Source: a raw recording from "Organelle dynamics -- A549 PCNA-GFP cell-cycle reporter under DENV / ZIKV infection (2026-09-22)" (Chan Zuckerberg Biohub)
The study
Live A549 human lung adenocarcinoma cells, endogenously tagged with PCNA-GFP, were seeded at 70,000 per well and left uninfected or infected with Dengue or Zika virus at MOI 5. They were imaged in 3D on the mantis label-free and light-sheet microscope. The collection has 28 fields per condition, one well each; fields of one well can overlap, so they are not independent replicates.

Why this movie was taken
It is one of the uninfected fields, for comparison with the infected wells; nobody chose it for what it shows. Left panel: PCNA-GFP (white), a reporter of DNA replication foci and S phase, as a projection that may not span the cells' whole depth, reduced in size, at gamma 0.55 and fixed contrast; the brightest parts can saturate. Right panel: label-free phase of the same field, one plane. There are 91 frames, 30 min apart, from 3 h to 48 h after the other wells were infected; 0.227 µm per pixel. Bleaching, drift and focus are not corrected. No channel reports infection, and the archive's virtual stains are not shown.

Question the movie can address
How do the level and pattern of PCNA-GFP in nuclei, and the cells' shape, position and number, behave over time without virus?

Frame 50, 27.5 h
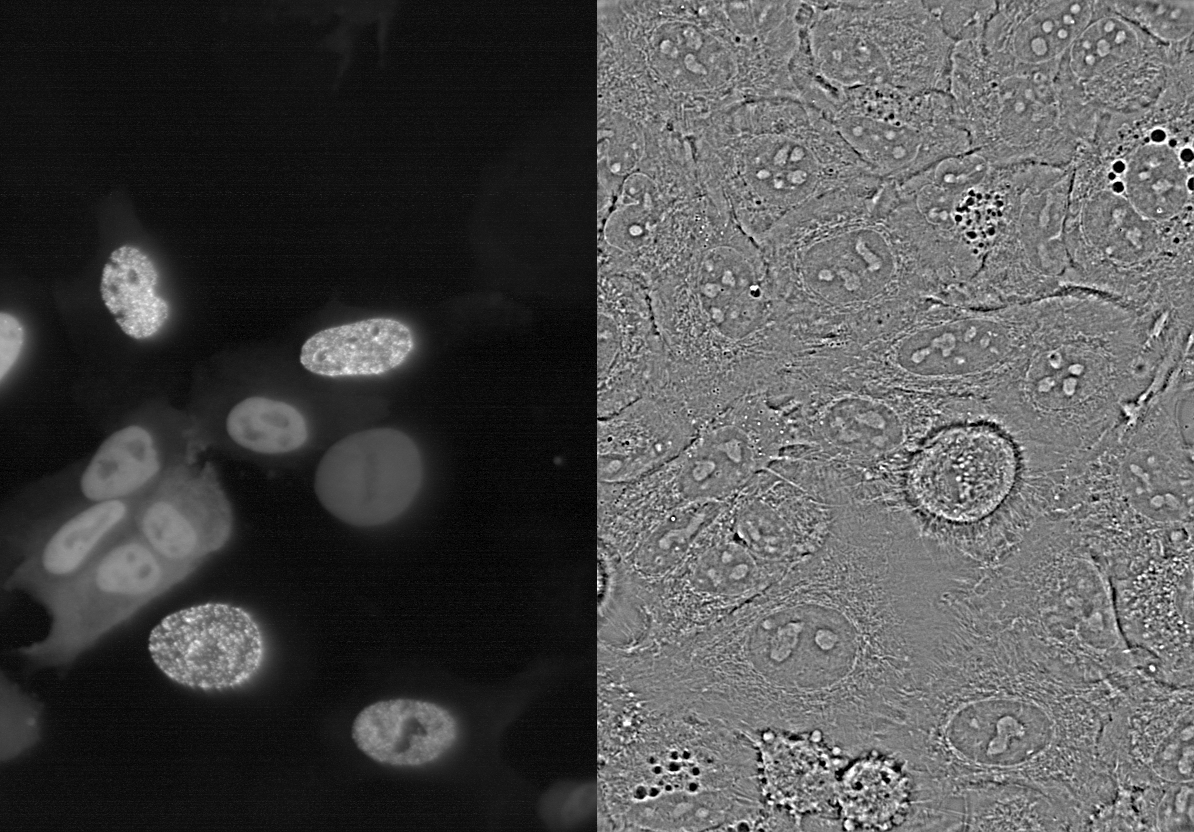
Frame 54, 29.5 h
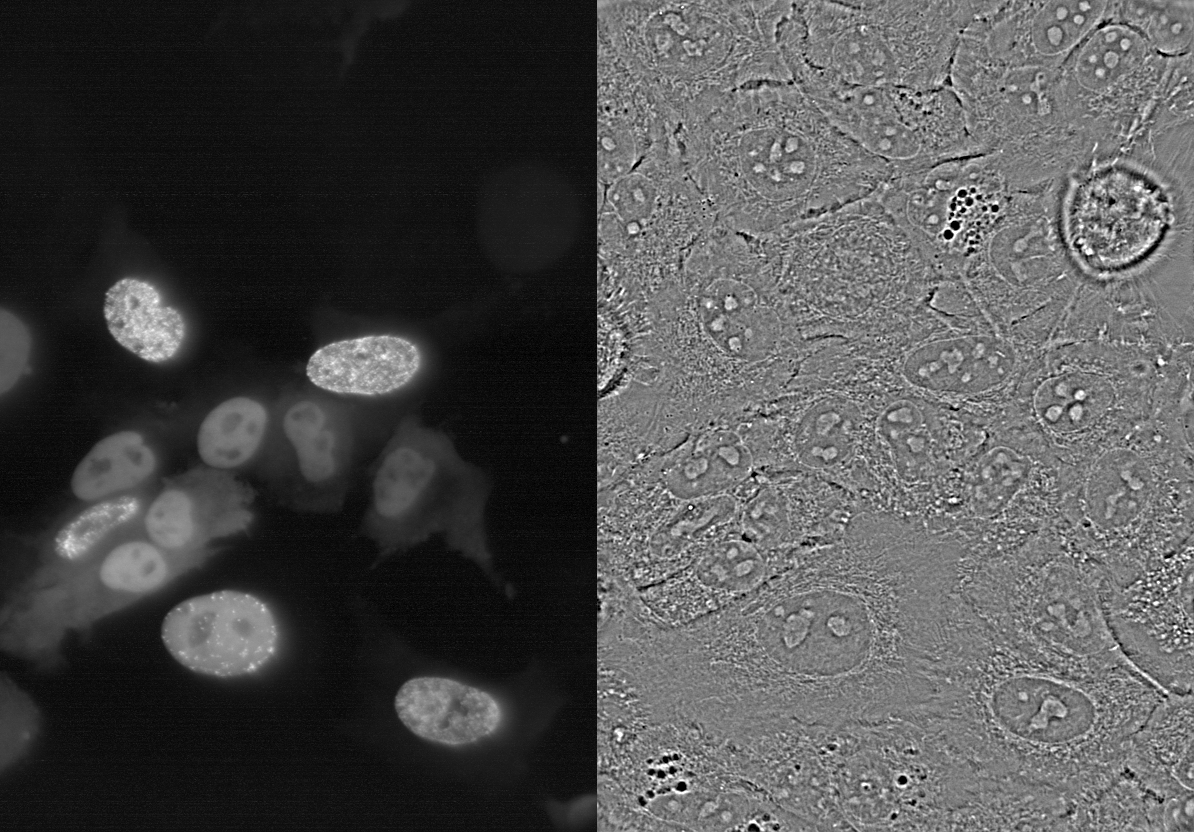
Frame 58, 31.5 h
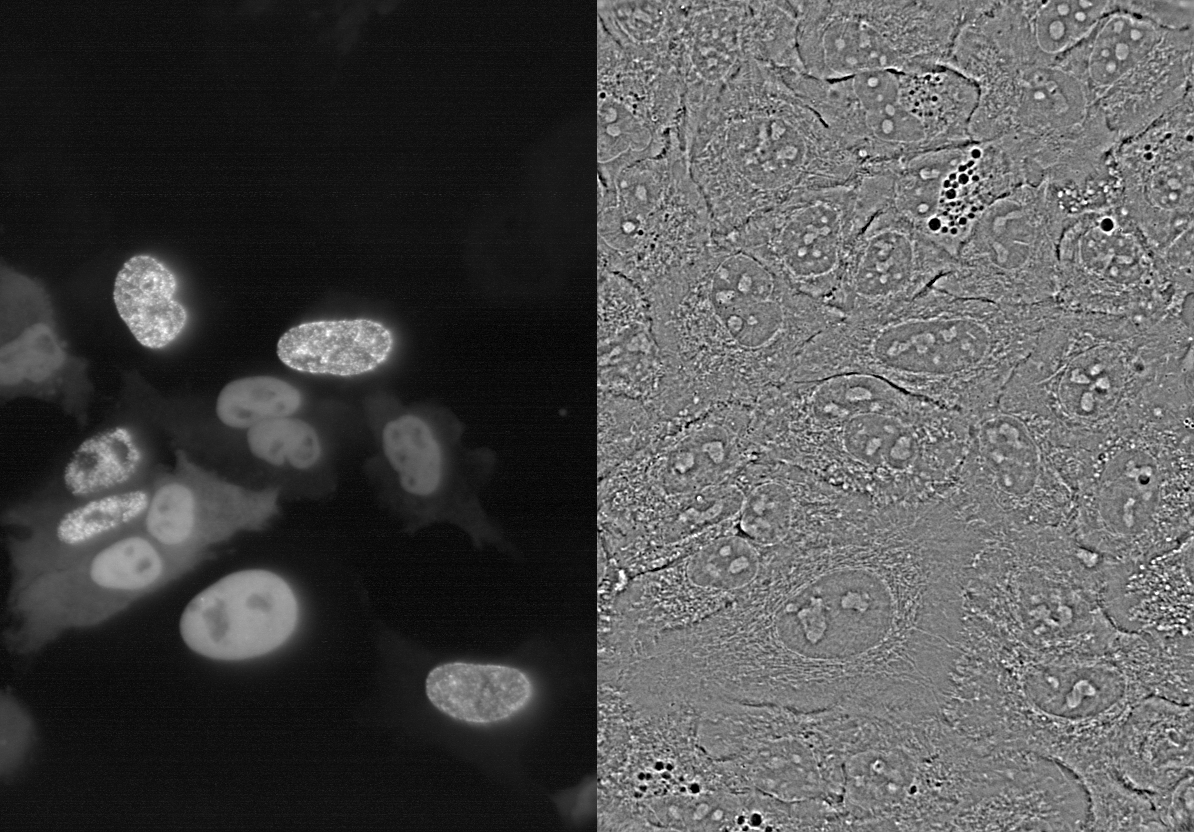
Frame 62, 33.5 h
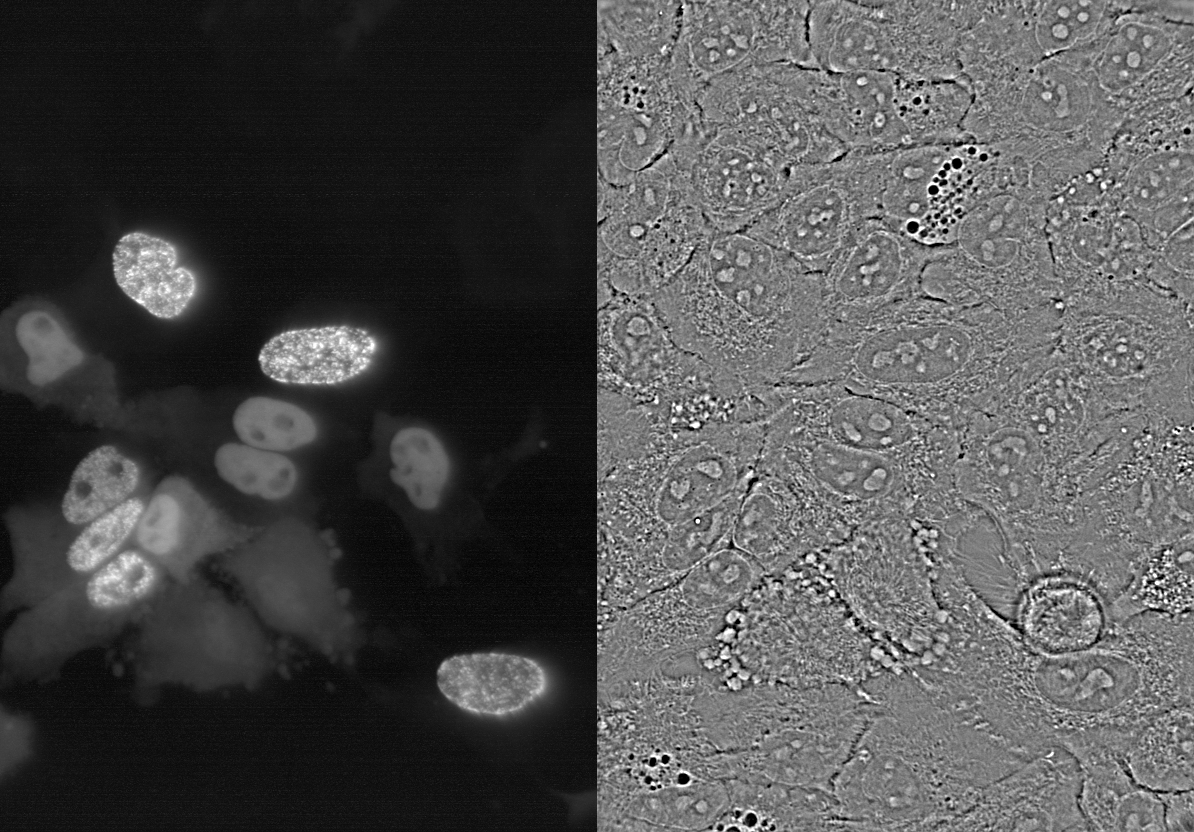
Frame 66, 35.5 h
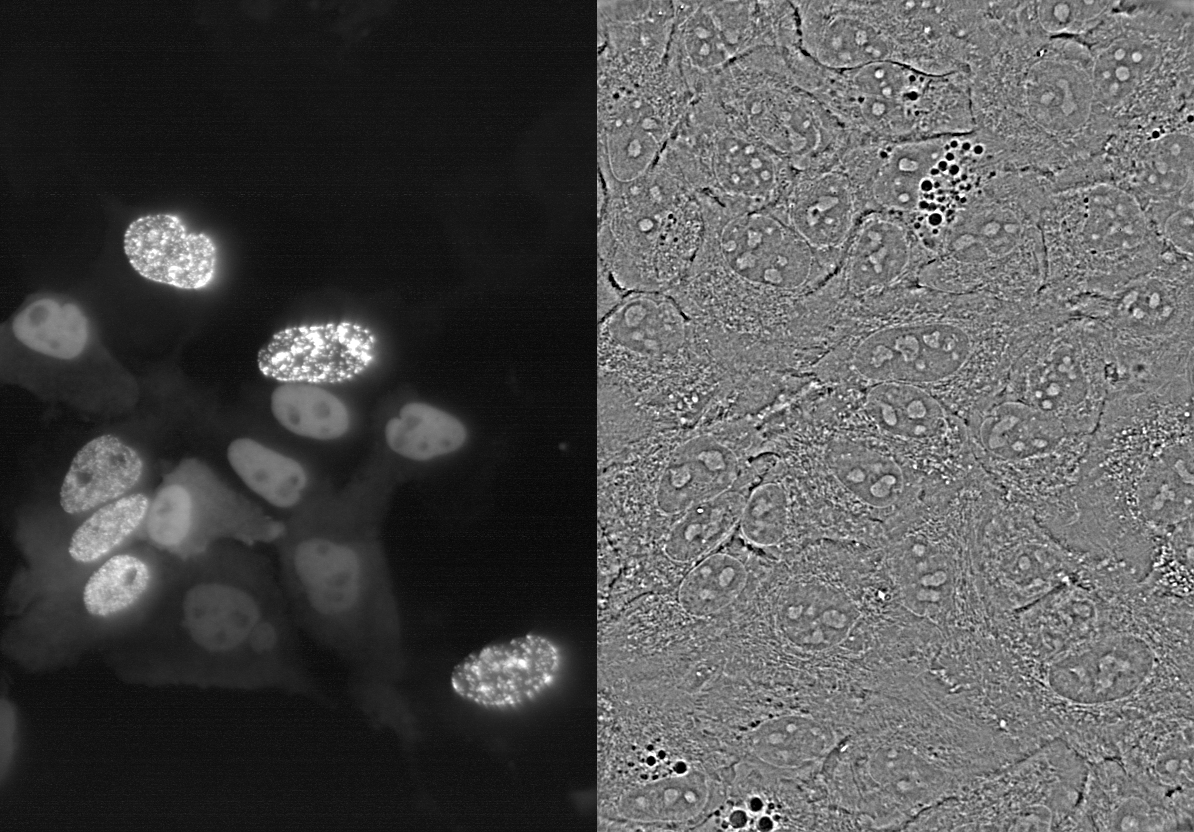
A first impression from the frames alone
A few PCNA points outlast bulk unloading by about 2 h, then the cell divides after a very short G2. Other nuclei clear their last foci in about 0.5-1 h. This one has mostly diffuse PCNA at 29.5 h but keeps small points, mainly at the rim, to about 31.5 h, and is in mitosis by 33.0 h after about 22 h of S. One daughter then carries the probable micronucleus. Late unfinished or repaired regions carried close to mitosis could link these events, but this is one cell and the link is a guess.

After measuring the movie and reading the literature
One cell is slow to finish copying DNA
In one of 24 uninfected cell divisions, a large nucleus kept several bright dots of the DNA-copying protein PCNA for about two hours after most had dispersed, more than any other nucleus measured, but it divided on an ordinary schedule once most of the protein had dispersed and the dots could not be tied to its daughter's misshapen nucleus.

One large nucleus really does finish DNA replication slowly. Its dense late-S foci at 29.0 h have mostly dispersed at 29.5 h, and what remains disappears point by point: 35, 13, 6, 5 and 1 at successive half-hours. The last clear point is at 31.5 h; fainter ones later are near noise.

Across 24 nuclei in five control fields it stands out. Almost all have a few residual points in the first diffuse frame (22 of 24), and the median tail is two frames. Only one other reaches five frames, with fewer and weaker points, and at stricter thresholds none exceeds three. Moving this nucleus one frame later, the most that 30-min sampling should allow, still leaves it highest, 6 points against at most 4. The rim is enriched, but holds 26 of 60 points rather than most.

The 'very short G2' does not hold: bulk unloading to mitosis takes 3.5 h, against a median of 3.0 h and a range of 1.0-5.5 h. Only the gap from the last point is short, 1.5 h, and three other nuclei match or beat it. Earlier work links the start of mitotic kinase activity to loss of the bulk of foci (PMC6039720), which would fit this; I did not test it.

The nucleus also has the largest area of 24 and the longest S phase of the ten measured, 19.5 h against 14.0-17.0 h. A slow finish to a long S phase is the simplest account. Area does not predict tail length, though, and DNA content was not imaged.

The link to the daughter's micronucleus is not supported. Budded, split or strongly lobed daughters followed 2 or 3 of 7 longer tails and 5 of 15 shorter ones. Speaking for the link, the two longest tails at the strictest threshold both led to a budded daughter, but that is two cells, and I had seen them before scoring.

Projection hides depth and the display saturates. Neither readily makes points that last for successive frames, but projection makes the rim share uncertain, and 30-min sampling blurs every interval. All control cells share one well.

In print, the nearest opened result already uses the last PCNA focus as the end of S phase (PMC3447815). Slow loss after cyclin A2 depletion (PMC7812317) and synthesis through G2 under mild stress (PMC9226383) are also described. What remains is one quantified slow case. Whether its points are synthesis, repair or late unloading is untested; EdU with imaging every 5 min would tell.

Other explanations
1. Unfinished or repaired regions carried close to mitosis and causing the daughter's micronucleus (about 8%). For: points to within 1.5 h of mitosis; longest S; at the 30% threshold the only two tails of 3 or more frames (this nucleus and other4 track 4) both give a daughter with a bud. Against: scored with codes hidden, budded, split or strongly lobed daughters follow 2 of 7 tails of 3 or more frames (3 of 7 counting a small body seen near main track 45 only in an earlier frame view) and 5 of 15 shorter tails; Fisher p=1.0 either way. I had already seen most of these cells, so the masking is partial, and seven long tails cannot exclude a modest link.
2. Delayed PCNA unloading after synthesis has ended (about 12%). For: PCNA marks the clamp, not synthesis. Against: most PCNA is released within one frame. Not excluded.
3. Reduced cyclin A2 activity, which makes foci decline gradually (about 4%). Against: mitosis follows on time.
4. Artefact or misalignment (about 6%). Noise, saturation and focus do not produce points seen over successive frames; one-frame misalignment shrinks but does not remove the excess.

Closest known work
NEAREST: PMC3447815 (opened, passages): live endogenous PCNA in HeLa; the end of S is scored as 'resolution of the last remaining focus', G2 is 129 +/- 15 min from that point. Same: last-focus measure in unperturbed cells. Differs: another line, S of 7.2 h, no tail after bulk unloading reported in the passages read. LEFT AS NEW: only one quantified slow case, with a tail comparison across 24 A549 nuclei.
PMC6039720 (opened, passages): 'the last few bright PCNA foci at the end of S-phase' are noted, and PLK1 activity appears when the bulk of foci disappear. Fits the ordinary bulk-to-mitosis time here; no micronucleus test in the passages read.
PMC7812317 (opened, passages): foci fall sharply at S/G2 in controls and gradually after cyclin A2 depletion. Same: gradual loss. Differs: depletion, PLK1 activity stays low.
PMC9226383 (opened, passages): synthesis continues through G2 under mild aphidicolin; unperturbed G2 shows little. Closest to the reader's idea; drug-treated, EdU.
PMC5464964 (opened, passages): endogenous PCNA reporter; S/G2 set at maximum granularity.
PMC4956615 (abstract only): PCNA kept into G2/M destabilises the genome in elg1-delta yeast.

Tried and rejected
Short G2 from bulk unloading: rejected (3.5 h against a median of 3.0 h). Tail predicts abnormal daughters: partly masked scoring, 2-3 of 7 against 5 of 15, p=1.0; two divisions unscorable. Size as sole cause: rho 0.19, not supported. Half-life fit: 0.43 h here, 0.13-0.37 h in ten others and 0.83 h in other5 track 11, but zeros were set to 0.5 and few points enter each fit, so I do not rely on it. The first detector counted nucleolar edges and neighbouring nuclei and was replaced. S onset was measurable in only 10 of the 21 nuclei tried. The 24 were picked by an automatic granularity drop; a few edge-cut or saturated nuclei were left out.

